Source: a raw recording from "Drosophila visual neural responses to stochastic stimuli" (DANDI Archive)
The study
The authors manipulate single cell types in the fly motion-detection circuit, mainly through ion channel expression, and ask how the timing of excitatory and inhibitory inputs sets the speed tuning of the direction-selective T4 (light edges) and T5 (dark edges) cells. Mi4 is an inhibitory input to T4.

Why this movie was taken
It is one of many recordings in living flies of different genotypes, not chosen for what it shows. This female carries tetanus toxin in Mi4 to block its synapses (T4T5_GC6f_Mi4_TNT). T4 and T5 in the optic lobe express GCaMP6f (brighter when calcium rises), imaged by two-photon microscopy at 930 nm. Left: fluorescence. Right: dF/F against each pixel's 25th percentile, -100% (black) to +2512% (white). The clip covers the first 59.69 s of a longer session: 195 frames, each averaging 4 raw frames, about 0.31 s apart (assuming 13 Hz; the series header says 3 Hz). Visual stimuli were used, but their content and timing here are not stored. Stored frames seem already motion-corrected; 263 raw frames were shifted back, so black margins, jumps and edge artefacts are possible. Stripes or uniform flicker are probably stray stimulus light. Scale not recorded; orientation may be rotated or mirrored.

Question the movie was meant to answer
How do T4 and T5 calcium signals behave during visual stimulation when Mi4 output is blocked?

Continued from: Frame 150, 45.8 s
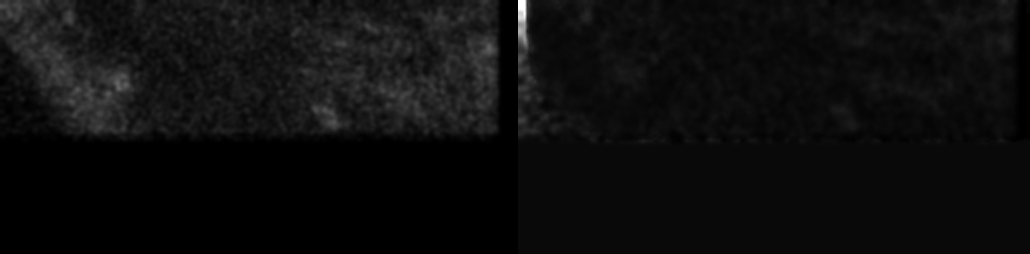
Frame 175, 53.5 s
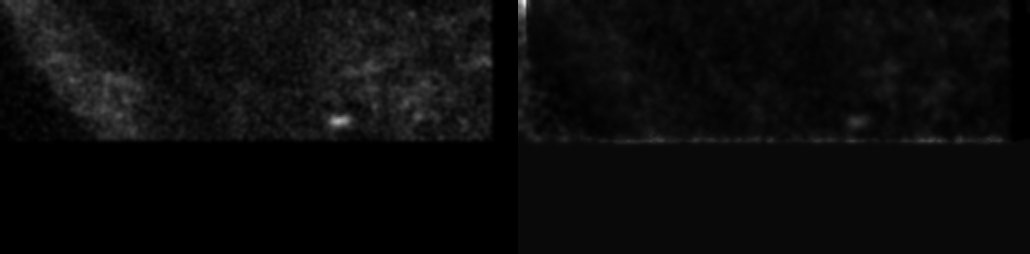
A local group of T4/T5 neurites probably has a brief calcium transient at 46.8 to 47.7 s, moving toward the rind as at 34 s. Separate streaks light up in mid-neuropil at 46.8 s, merge into an oblique patch nearer the rind at 47.1 s, and extend farther rindward as a fainter branching outline by 47.4 s, with matching dF/F; by 48.0 s they have almost faded. Shrinking coverage hides the far side but cannot create the advancing edge. The onset coincides with a focal switch from the low spot to the rind's inner spot, yet the rind spot then stays in view while the activity moves and fades, which fits calcium better than refocusing. A control fly with intact Mi4 peaks at 46.5 s and also repeats the course of its own 34 s bout, so a shared stimulus is likely.

The planes then keep trading: the low mid-neuropil spot shows at 48.9 to 49.8 s, the rind spot at 50.2 to 50.8 s, and the low spot again from 51.1 s. At 51.4 to 52.0 s a row of beads near the rind and a weak patch farther out appear and vanish while the low spot fades, so a third depth is as likely as brief activity. The low spot is bright again at 53.5 s. Even with Mi4 silenced, the clearest response stays confined and short.

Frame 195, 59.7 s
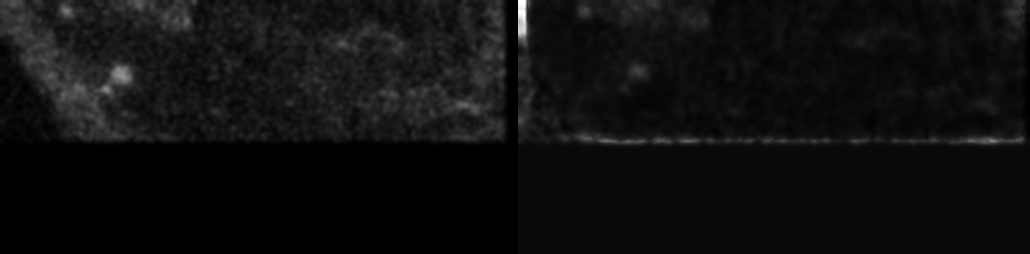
The T4/T5 neurites stay near resting calcium almost to the end of the clip, with no strong bout like those at 12, 24 and 34 s. Weak fibrous signal in mid-neuropil and at the far edge comes and goes without building.

The clearest changes before the last frame are probably movement in depth. The rind's inner spot and its bead dominate at 54.2 to 55.4 s, 57.2 to 58.2 s and 59.7 s, and the low mid-neuropil spot at 56.0 to 56.6 s and 58.5 to 59.1 s. Both show at 55.7 s, as expected at an intermediate depth or in an average across both planes.

A patch beside the rind more than doubles in brightness at 59.7 s, with matching dF/F. It lies where the activity leading into the 12 s bout was first seen, and three control flies with intact Mi4 are also becoming active by 57 to 59 s of their recordings, so it may be the start of a new stimulus response. Its abrupt straight side and the simultaneous return of the rind spot keep a seam or refocusing possible. Over this minute, activity was local and intermittent with Mi4 silenced; its effect on T4 tuning remains untested without stimulus timing.

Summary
T4 and T5 neurons detect the direction of moving light and dark edges and send axons to four direction-specific lobula plate layers. In other work, Mi4 inhibition helps T4 reject motion in the wrong direction [PMC7069908]; here tetanus toxin should block that output. Through most of the minute the labelled neurites stayed near resting calcium, and small groups became active in short bouts. Activity first appeared beside the cell-body rind at about 11 s and spread through mid-neuropil to the far edge by 13.5 s, leaving a weaker signal until about 18.5 s. At 23.7–25.8 s it followed a similar outward course. At 33.8–35.4 s it began on the far side and moved toward the rind, and a smaller transient at 46.8–47.7 s moved the same way. Between bouts, a spot at the rind and a low mid-neuropil spot repeatedly traded places, so the tissue probably moved in depth, which blurs the bouts' exact onsets and paths.

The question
The movie answers this partly. With Mi4 output presumably blocked, T4/T5 calcium signals were local and intermittent, and the larger bouts mostly faded within two to three seconds. The 12.6 and 24.6 s frames show strong signals confined to part of the neuropil; those at 0.0, 36.0 and 53.5 s show it largely quiet. I saw no widespread or persistent excitation in this strip. The bouts were probably visually driven: three control flies with intact Mi4 peaked at 12.0–12.9 s and again at 34.2–34.5 s of their recordings, and the Mi4-driver control also peaked at 24.6 and 46.5 s. This assumes that the recordings share one stimulus schedule. The similar timing also means that it cannot be credited to Mi4 silencing. Response sizes cannot be compared across these flies, T4 and T5 share one indicator, and stimulus content is missing, so the movie does not show what blocking Mi4 does to T4 direction or speed tuning.

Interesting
1. Activity travelled outward at 12 and 24 s but toward the rind at 34 and 47 s. Neighbouring retinotopic columns, or different lobula plate layers, are probably recruited in turn as motion direction changes. Focal shifts could distort this path, but in the Mi4-driver control activity also ran one way in its 12 s bout and the opposite way at 34 and 46 s. Confidence is moderate to fairly high. Aligning the recordings to the stimulus log would test it.

2. Activity was rising or peaking at matching times in several flies, near 12, 24, 34 and 46 s, and perhaps again near 58 s, when the last frame here shows a new patch beside the rind. A fixed stimulus schedule explains this better than spontaneous circuit activity. Confidence is fairly high for 12 and 34 s and lower for the others, which two other Mi4-silenced flies shared poorly. Recordings in darkness would separate the two.

3. The rind spot and the low mid-neuropil spot alternated repeatedly. Brain movement, perhaps from muscle or gut contractions, is the likely cause (moderately confident; the source is a guess). The rind itself about doubled in brightness during the 12 and 34 s bouts, which could be calcium in T4/T5 cell bodies or a change of focus. Simultaneous body video and a red structural marker would test the movement; a z-stack would test the cells' identity.

